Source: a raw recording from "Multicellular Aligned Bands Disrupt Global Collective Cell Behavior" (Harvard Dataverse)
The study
The authors confine primary pig aortic valve interstitial cells to microcontact-printed circular collagen islands, nominally 400 µm across, on ~20 kPa polyacrylamide gels, and study how the cells organise and behave collectively. Other experiments in the archive image islands daily, untreated or with calcium depleted by EDTA.

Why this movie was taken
It is one of a set of time-lapses of untreated islands, made to follow cells within an island over about a day. Single panel. Grey is phase contrast; red is the authors' overlay, inferred to be propidium iodide (nuclei of dead cells), applied at the start. Red brightness is uncalibrated and changes across the whole experiment, so fading does not show recovery or clearance. There are 50 frames with no printed clock or scale; 30 min per frame (about 24.5 h in all) and about 1 µm per pixel are inferred. Cell type is inferred from the paper; culture age at the start is unknown. The crop follows the island; black margins lie outside the camera field. Sudden whole-frame changes in focus or shading are artefacts. Grey was normalised frame by frame.

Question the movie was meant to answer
How do the arrangement, shape and movement of cells in a confined island change, if at all, over about a day, and where do red-marked cells lie?

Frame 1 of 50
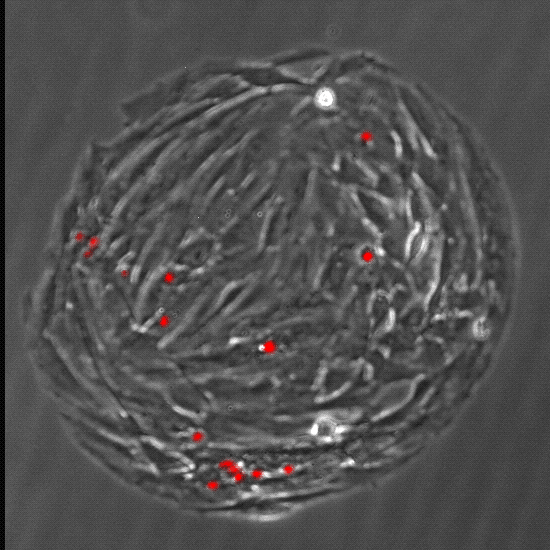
Valve interstitial cells are the fibroblast-like cells that maintain the collagen-rich matrix of the aortic valve. When activated, they can become contractile myofibroblasts, pulling on matrix through actomyosin and focal adhesions and on neighbours through cell-cell junctions. Here collagen adhesion is restricted to a disc on a compliant gel, so the cells cannot spread outward and must crowd, align and balance their tension within a circular boundary. The movie asks whether that arrangement is stable or remodels over a day, and where cells die.

The island is already a confluent, largely spindle-shaped sheet with regional order. Cells along much of the rim lie parallel to the edge, as is common for elongated cells meeting a boundary. Inside, a broad domain shares one oblique axis, then bends into edge-parallel cells below, while the right-hand interior is more disordered, with short, curved, phase-bright cell borders. A circle cannot be filled with one orientation that also follows its edge, so such mismatches are expected.

Propidium-marked nuclei, presumably of dead cells, cluster near the lower and left margins, with others scattered inside. A round, refractile, unmarked cell near the top could be dividing or loosely attached. One frame cannot show movement or contraction.

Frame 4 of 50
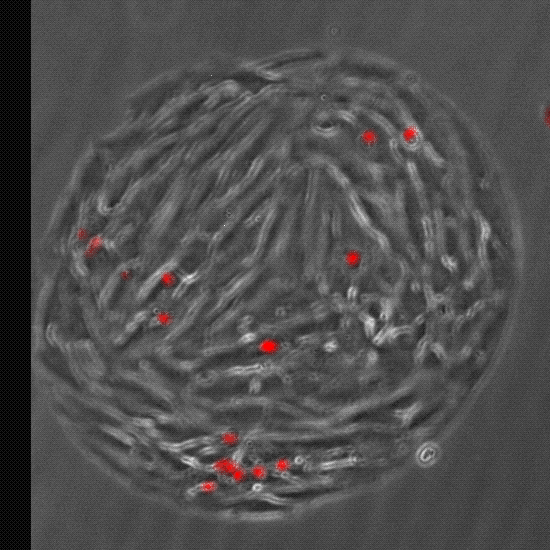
The island keeps its overall shape and its broad oblique domain over about 1.5 h, but individual cells are remodelling within it. The refractile cell near the top elongates and then flattens into curved outlines, so it was probably dividing and respreading rather than loosely attached, although separate daughters are not clearly resolved. Another cell in the right interior rounds up, brightens and looks lobed before losing its rounded form, perhaps also a division. Around these sites, longer cells now fan downward from the upper centre, making the upper right less disordered, partly helped by changing focus.

Most propidium-marked nuclei hold position, but the central-right one shifts inward and one near the lower margin is displaced tens of micrometres along the local cell axis, toward the cluster. Living neighbours probably carry them by crawling or pulling. A newly marked round body at the upper right could be a recent death or a settled floating cell. An unmarked round cell travels along the lower-right rim, suggesting weak adhesion.

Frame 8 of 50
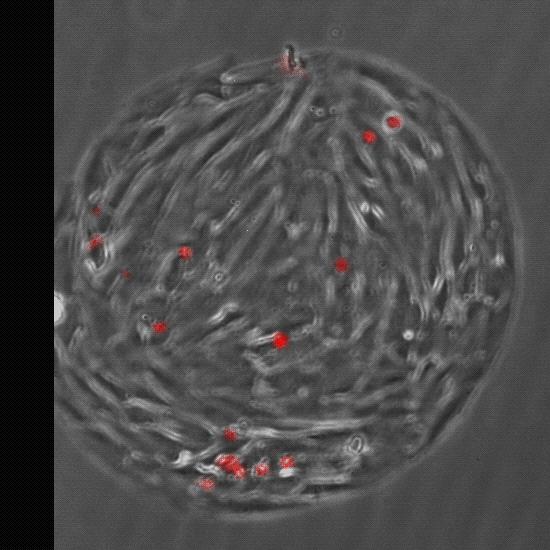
The sheet is still fluid inside its fixed outline. On the right, the short, tangled cells have largely given way to longer cells running down from the upper apex, completing an arch that mirrors the oblique domain. Elongated neighbours probably align by crawling and pushing past one another. The lower left interior instead loses distinct spindles, perhaps through flatter spreading, though focus may contribute.

Propidium-marked nuclei act as passive tracers: two left-interior nuclei, initially neighbours, roughly double their separation. One moves about 27 µm up the oblique cell axis (taking the island as 400 µm across), mostly in the last hour, while the other drifts slightly back. This suggests local streaming in opposite directions rather than rotation of the whole island. Most nuclei in the lower cluster barely move.

The unmarked round cell crosses onto the lower sheet, then nearly stops, probably lodging there. The irregular marked body at the top rim arrives from outside, so it is not evidence of a death there. At the lower-left rim, a refractile, pinched body lies along the edge in a single frame, probably a rim cell rounding or dividing at the border of the camera field. Two bright, adjacent bodies at the upper right may be a new division.

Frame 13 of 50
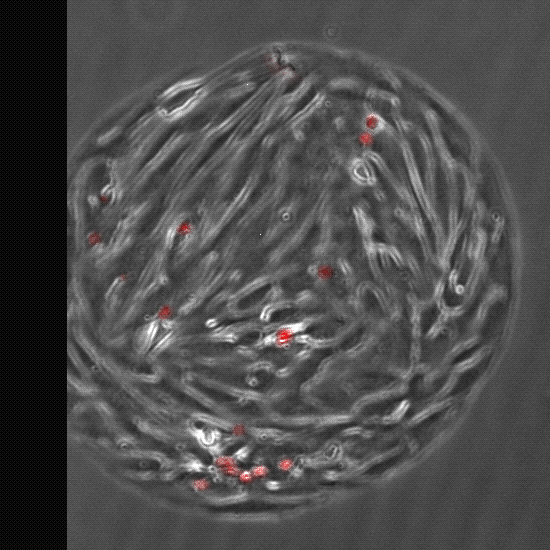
Cell division now appears to contribute to the remodelling. In the right interior, several cells retract into refractile, unmarked spheres within about an hour; one becomes a doublet half an hour later, while others lose their rounded form and rejoin the sheet. Mitotic rounding fits best, though transient detachment is possible. The left rim briefly holds a bright pair, probably daughters, and cells at the upper-left rim and lower cluster are now contracting.

Spindle cells nevertheless keep the arch. Its right limb lengthens and meets rim-aligned cells, while elongated cells reappear at lower left, so their earlier loss was probably mostly focus. Oblique and edge-parallel streams now meet there in a wedge.

The left-interior tracers correct my suggestion of sustained opposite streaming: the leading dead nucleus advances another 20 µm or so within an hour, then stalls, while the trailing one later follows it slowly. Movement is therefore intermittent. The central-right nucleus drifts inward, whereas the lower cluster stays largely in place.

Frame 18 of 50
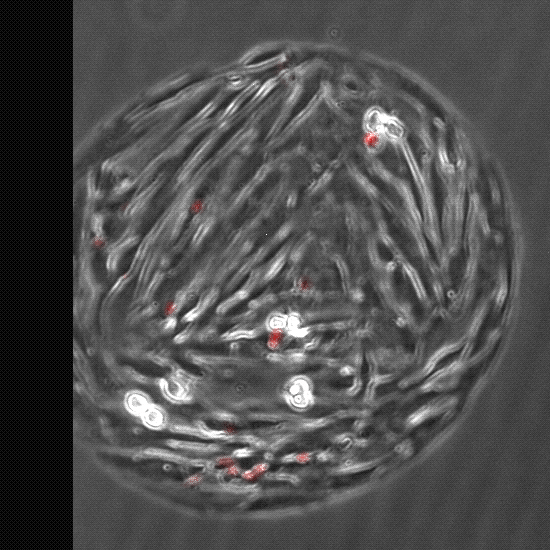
Confluence has not stopped these cells dividing: divisions come in quick succession across the island over about 2.5 h, strengthening the mitotic reading. The contracted upper-left rim cell becomes a doublet within half an hour. In the lower left, an elongated cell becomes a sphere, then paired spheres lying roughly along the neighbouring edge-parallel cells. In the oblique domain, a spindle rounds, splits along that domain's axis, and its products soon merge with aligned spindles. Retained adhesions and neighbour pressure probably guide division and respreading, so new cells join the existing pattern instead of erasing it. The densest burst surrounds the central dead nucleus, where several rounded outlines crowd together at about 7 h; a doublet remains there at the end. Another doublet forms at the upper right, while a lower-central cell is still rounding.

Short oblique spindles now fill more of the centre, sharpening its boundary with the transverse cells below. Dead nuclei beside dividing cells remain separate from them. The leading left tracer resumes its upward movement, by about 20 µm, while the trailing one advances and then falls back to near its starting point, so streaming remains intermittent. The central-right nucleus continues inward.

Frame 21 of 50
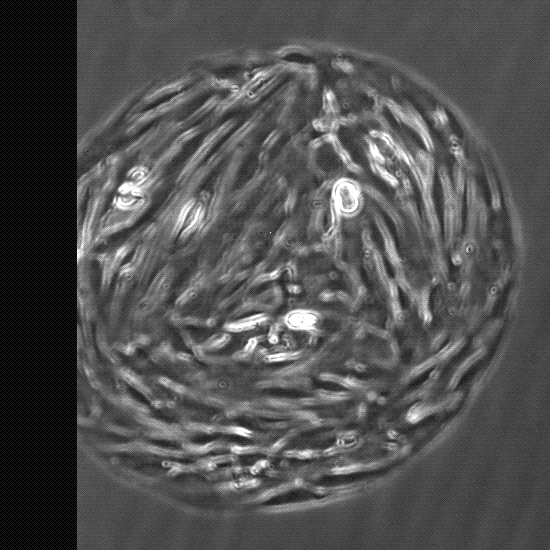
Division continues without breaking up the sheet. The lower-left daughters elongate along the local axis within half an hour, and the upper-right doublet flattens into spindles. New cells round up in succession at lower left, lower right, upper left and on the left side; each loses its sphere within 30–60 min. Daughters probably rebuild focal adhesions quickly and take their orientation from neighbours. A rounded, bilobed cell at the upper right and another pair on the left are probably dividing now. The central doublet differs: it becomes a compact oval, still refractile after 1.5 h, so respreading there is delayed or adhesion is weak.

Three aligned streams now frame a triangle, with corners at the apex, lower left and lower right. Short, disordered cells fill a lens-shaped pocket in its lower centre, where incompatible orientations probably meet.

Propidium signal fades everywhere, ending tracer tracking; a small bright body stays where the central dead nucleus lay, so its disappearance does not show clearance.

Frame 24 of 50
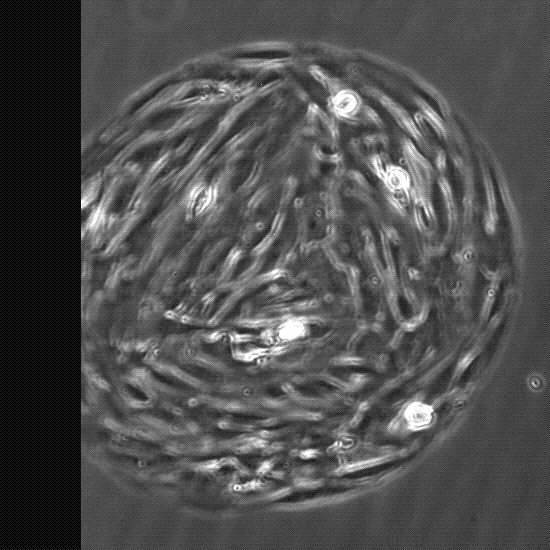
Cells keep dividing one after another along the island's central axis, and each division leaves the surrounding streams intact. The bilobed cell at centre-right opens within half an hour into a horseshoe of two limbs, probably daughters respreading, and then merges with the sheet. Just above it, a second cell rounds, becomes two clear spheres by the next half hour, and has flattened by the one after. That speed suggests the daughters regain adhesion quickly, even in a crowded layer. Others now round up at the apex, upper right and lower right, while one at lower left is spherical only briefly.

In the lower-central pocket, short disordered cells give way to longer spindles, which converge with the oblique stream in a sharp wedge at its left corner. Neighbour contact and elongation are probably ordering the pocket, though orientations still clash there. The compact oval beside it stays refractile about 3 h on and turns irregular, so poor respreading or damage now looks likelier than a slow division; without usable propidium signal, death cannot be judged.

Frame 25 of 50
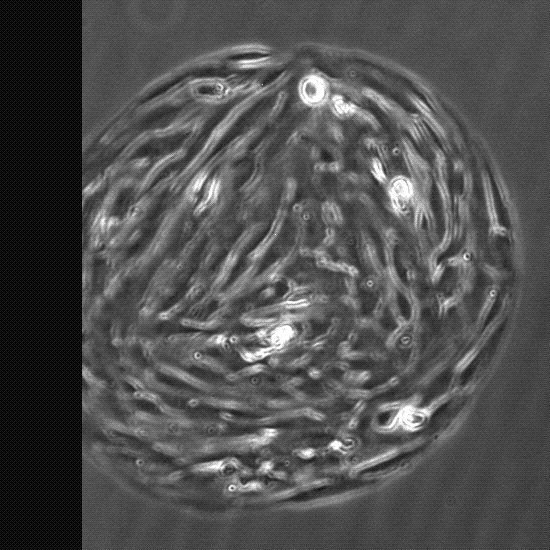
Division and respreading continue while the three streams hold their directions, so the pattern outlasts the cells' brief losses of shape. At the apex, a smooth sphere appears about 30 µm from where the earlier sphere lay, and an irregular, tapering body now occupies that earlier site. Most likely the first cell is respreading along the right-hand stream while a neighbouring spindle rounds up, since a spindle end beside the new sphere has gone. With 30 min between frames, movement of the original sphere or separation of its daughters remains possible.

The upper-right sphere gains a smaller lobe along the local cell axis, perhaps an early division. The lower-right one opens into a loop with a thin process along the rim, suggesting renewed adhesion. In the oblique domain, a lens-shaped cell resolves into two parallel bright streaks, possibly daughters elongating side by side.

The compact oval in the lower-central pocket becomes more irregular and granular, which further favours damage or failed respreading, though death remains unproven.

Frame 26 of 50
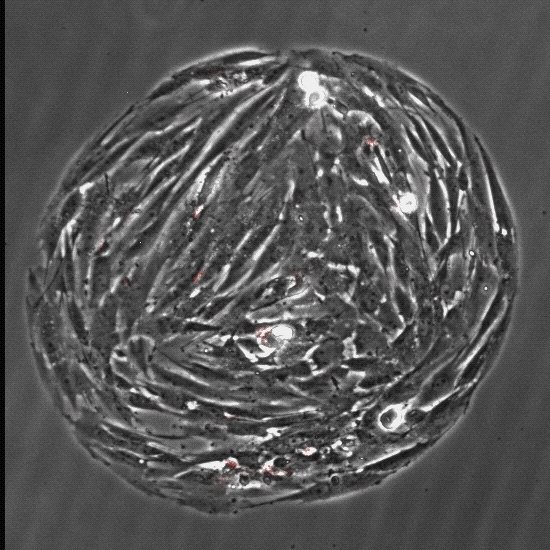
The apex cell has divided: its smooth sphere is now two touching spheres straddling the same spot, so that cell rounded for mitosis rather than detaching. The tapering body beside it no longer stands out, consistent with respreading into the right-hand stream. The lobed upper-right cell is a single sphere again, so I would no longer call that lobe an early division. At lower right, the looped cell is a ring with a tapered process, still only partly spread.

Propidium signal is readable again, showing that dead nuclei persist in the lower cluster and along the oblique stream; its return does not indicate new deaths. One mark lies against the compact oval rather than over it, so a dead cell adjoins it, but its own death remains unproven.

The three streams persist, and broad, curved cells occupy their lower-left junction, probably accommodating conflicting orientations. Sharper focus and a shifted field reveal these cells, so their arrangement need not be new.

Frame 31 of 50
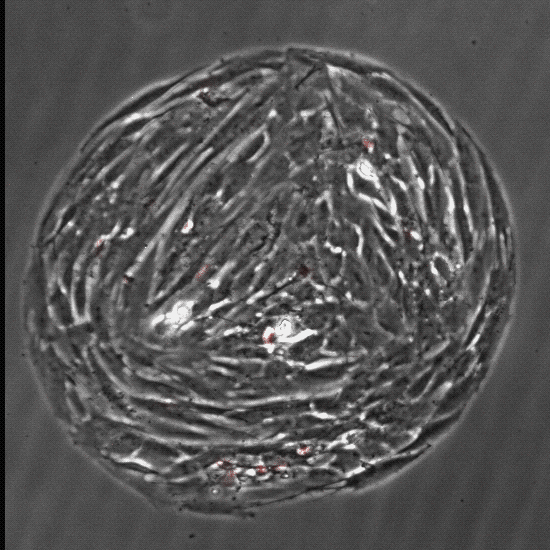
Division and respreading still turn over individual cells while the three streams keep their directions. The apex daughters lose their spheres within half an hour, consistent with rapid readhesion, and the looped lower-right cell rejoins the sheet as quickly. The upper-right cell stays refractile for another 1.5 h, becomes lobed, then flattens among the spindles, so it may have divided after all. Beside it in the right-hand stream, a cell rounds and half an hour later two long, parallel processes occupy its site, probably daughters elongating along their neighbours. At the lower-left junction, another cell stays rounded for about an hour, then becomes lobed with processes along the oblique axis. It is probably dividing or respreading, but no clear doublet appears.

Between the oblique and right-hand streams, a broad, flat cell with a visible nucleus persists for about 2 h, so not every cell there is forced into a spindle. The compact oval remains refractile beside its dead neighbour, again suggesting failed respreading. One left-interior dead nucleus slips about 13 µm back down the oblique axis while another there creeps a few micrometres up, and the lower cluster drifts less than 10 µm. Local movement is reversible and slow, without visible island rotation.

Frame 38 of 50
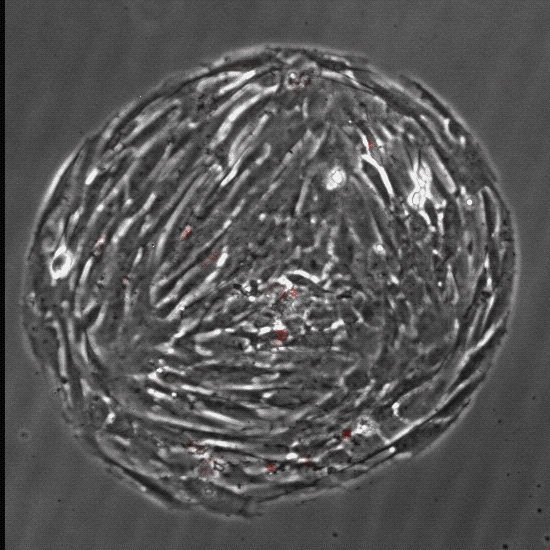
The compact oval in the lower-central pocket now dies, or very nearly certainly does, supporting damage over delayed division. It rounds into a smooth sphere with a sharp, swollen-looking outline, faint propidium appears inside it, and half an hour later it is lobed and strongly marked; by the next frame it has collapsed into granular remains with marked fragments. Other dead nuclei do not brighten in those frames, so the rise is local and fits loss of that cell's membrane barrier. An older, much dimmer dead nucleus has drifted alongside and may add some signal. What started the death is unknown. Surrounding cells stay joined.

Cells elsewhere still divide: the centre-right cell opens into elongated products, though a small refractile body nearby stays round to the end of the interval and may be a product that failed to respread. The oblique-domain cell forms a bright, lobed body that later flattens. New rounding begins at the left rim and upper right. The three streams persist.

The lower cluster is no longer stationary. Its rightmost nucleus travels about 37 µm along edge-parallel cells while left-hand marks shift up to 15 µm the other way, suggesting local shear between neighbours. The marked body near the apex first appears at the outer rim, then moves inward, so it is not evidence of a death there.

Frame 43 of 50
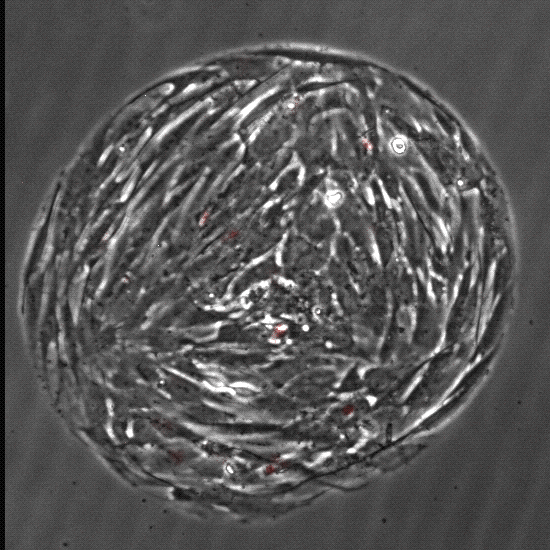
Cells at the rim and inside the streams still divide or briefly round. The left-rim sphere becomes lobed along the edge within half an hour and is gone by the next frame, while the upper-right body resolves into spindles. A lower-central cell rounds and, 30 min later, is replaced by long processes along the transverse stream; a new sphere near the upper-right rim is still round. The irregular refractile cell below the apex stays compact for all 2.5 h, so it probably adheres poorly or is damaged.

Below the apex, broad cells with curved borders now occupy more of the junction between oblique and right-hand streams, perhaps accommodating their clash, although focus helps reveal them.

The dead cell's remains spread into granules and small round bodies, with no visible gap opening.

Two inner dead nuclei ride 20–26 µm up the oblique stream, while two nearer the left rim barely move, suggesting shear within that stream. In the lower cluster, one nucleus drifts about 26 µm toward a stationary one, and the lower-right nucleus moves about 20 µm inward.

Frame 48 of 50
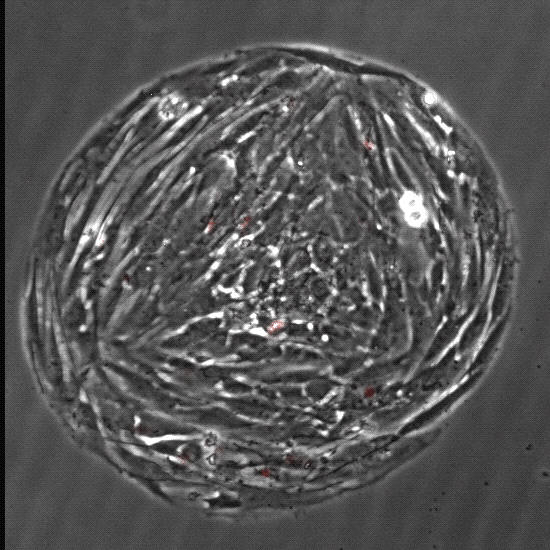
The three aligned streams sharpen while the centre stays disordered. Cells now converge into tight points at the apex and lower-left corner, while short, granular cells with web-like borders fill more of the middle, so I no longer think the pocket is steadily ordering. Alignment at the centre has fallen to about half its first-day-half level, while that of the surrounding streams is unchanged, so this is a local loss of order. Where the streams clash, just right of centre, orientation turns as in a trefoil −1/2 defect; three wedge-like +1/2 corners at the apex, lower left and lower right bring the total to the +1 that an edge-aligned disc needs. Discs of spindle cells usually hold only two +1/2 defects (PMC8767198), so the extra pair is not required and crowding or slow rearrangement probably keeps it.

Division probably continues: a bright doublet replaces spread cells in the right-hand stream within 30 min, lying roughly along it. An upper-left cell rounds just as fast, then turns lobed and granular; respreading or damage would both fit. The compact cell below the apex shrinks to a small ring over about 1.5 h and vanishes by the next frame, unmarked, so it probably detached.

A lower-right dead nucleus rides about 26 µm along the edge-parallel cells, then turns slightly back. Two inner oblique nuclei part, one moving about 15 µm up and the other about 8 µm down, while those near the left rim hardly move, again favouring local shear over whole-island rotation.

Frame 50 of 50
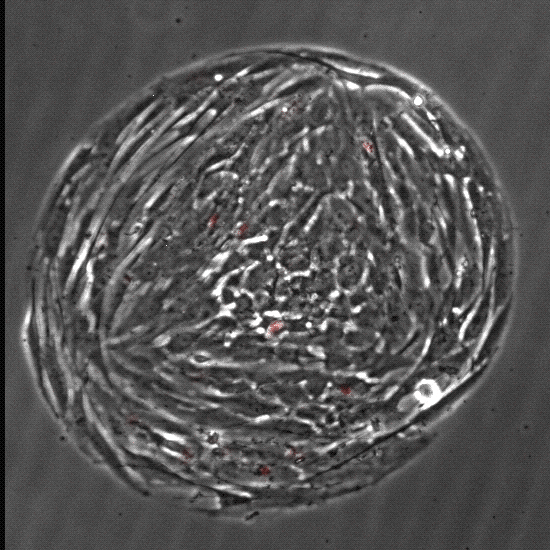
The island ends the day as it has behaved throughout: cells turn over quickly inside streams that outlast them. The right-stream doublet loses both spheres within half an hour, leaving broad outlines that become elongated borders along the stream, as expected if the daughters rebuild adhesions and align with neighbours. At lower left, an elongated cell contracts into a bright, lobed body, then two short parallel spindles occupy its place, probably another division. A newly rounded cell at the lower-right rim keeps a flat, tapered extension, so its fate is unresolved. The granular upper-left cell disappears without a propidium mark; respreading is likely, but detachment remains possible.

Streams still surround a disordered centre, where broad polygonal cells persist, and cells still converge tightly at the apex and lower left. The −1/2 point and the lower-right corner can no longer be told apart in the smoothed orientation, either because they have merged or because the centre is now too disordered to show them. The lower-right dead nucleus travels again, about 20 µm leftward along the transverse stream, mostly in the last half hour, while the lower cluster and central remains barely move. Motion therefore stays local and intermittent, without visible whole-island rotation.

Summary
The valve interstitial cells kept a confluent sheet on their adhesive disc while remodelling within it for about 24.5 h. At the start, an oblique domain met edge-parallel cells below and disordered cells at right. By 3.5 h, elongating cells completed an arch at right; from about 6 h a third corner appeared at lower right, and by 10 h three streams plainly framed a triangle. Neighbour contact, crawling and edge confinement probably maintained this order.

Cells repeatedly rounded throughout, with clear doublets from about 4–5 h and a burst around the centre near 7 h. Many respread within 30–60 min, so the streams outlasted individual cells' shapes. The centre gained some spindles by 8.5–11.5 h, then lost order, and by 23.5–24.5 h held short or polygonal cells. Around 18 h, a compact central cell very probably died without opening a visible gap.

Dead nuclei moved locally and intermittently, typically 10–40 µm over 1–4 h, with stalls and reversals. Distances take the island as 400 µm across.

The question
The movie answers this partly. Arrangement changes clearly: a mixed pattern (frame 1) becomes an arch (frames 8–13), then three streams (frames 21–50). Stream cells stay elongated, apart from brief rounding, while central cells end shorter and more polygonal (frames 48–50). Central alignment falls to about half its early level while that of the streams is unchanged. Sharper focus from frame 26 makes cells easier to see but does not explain the fall, which continues for 12 h afterwards and is absent in two other islands refocused at the same point.

Movement is mainly local. Neighbouring dead nuclei travel differently along streams (frames 8–13, 38–50), without visible whole-island rotation or lasting contraction; living-cell speeds remain unmeasured.

Marked nuclei begin clustered near the lower and left margins, with others inside (frame 1). Later marks remain in both places, and the one well-supported new death is central (frames 36–38). Fading and marked bodies arriving from outside prevent a reliable death count or map of new deaths.

The pattern need not be typical. A less crowded island settles with two facing corners and an aligned centre, while one labelled hyperconfluent has a disordered centre throughout, scattered with dead nuclei.

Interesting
1. From about 6 to 23.5 h the cell orientations contain three +1/2 corners and one −1/2 point just right of centre, which together meet the edge. Discs of spindle cells usually hold only two +1/2 defects (PMC8767198), so this island carries an extra pair. In the last hour the pair is no longer resolved; it may have merged, or the centre may be too disordered to show it. Crowding is a plausible reason for both the extra pair and the compact centre, and confined rat fibroblasts also change from spindle to compact shapes (PMC8478414). Orientation maps across islands of known density, with confocal imaging and myosin inhibition, would test this.

2. Several daughter pairs lie along local streams and rapidly realign, so division may renew the pattern rather than disrupt it. Division is well supported by the doublets; preferential orientation is only suggestive. Nuclear reporters could measure division angles against neighbours, followed by perturbing junctions or focal adhesions.

3. A refractile central cell, formed from a doublet that never respread, gains propidium at about 18 h and fragments beside an older dead nucleus. Its own death is well supported, because the signal rises inside it while other marks stay steady. Orientation mismatch, poor adhesion or failed division could be the cause; nothing here separates them. Lineage tracking with caspase and calibrated membrane-integrity reporters, mapped against defects in many islands, would test the link.

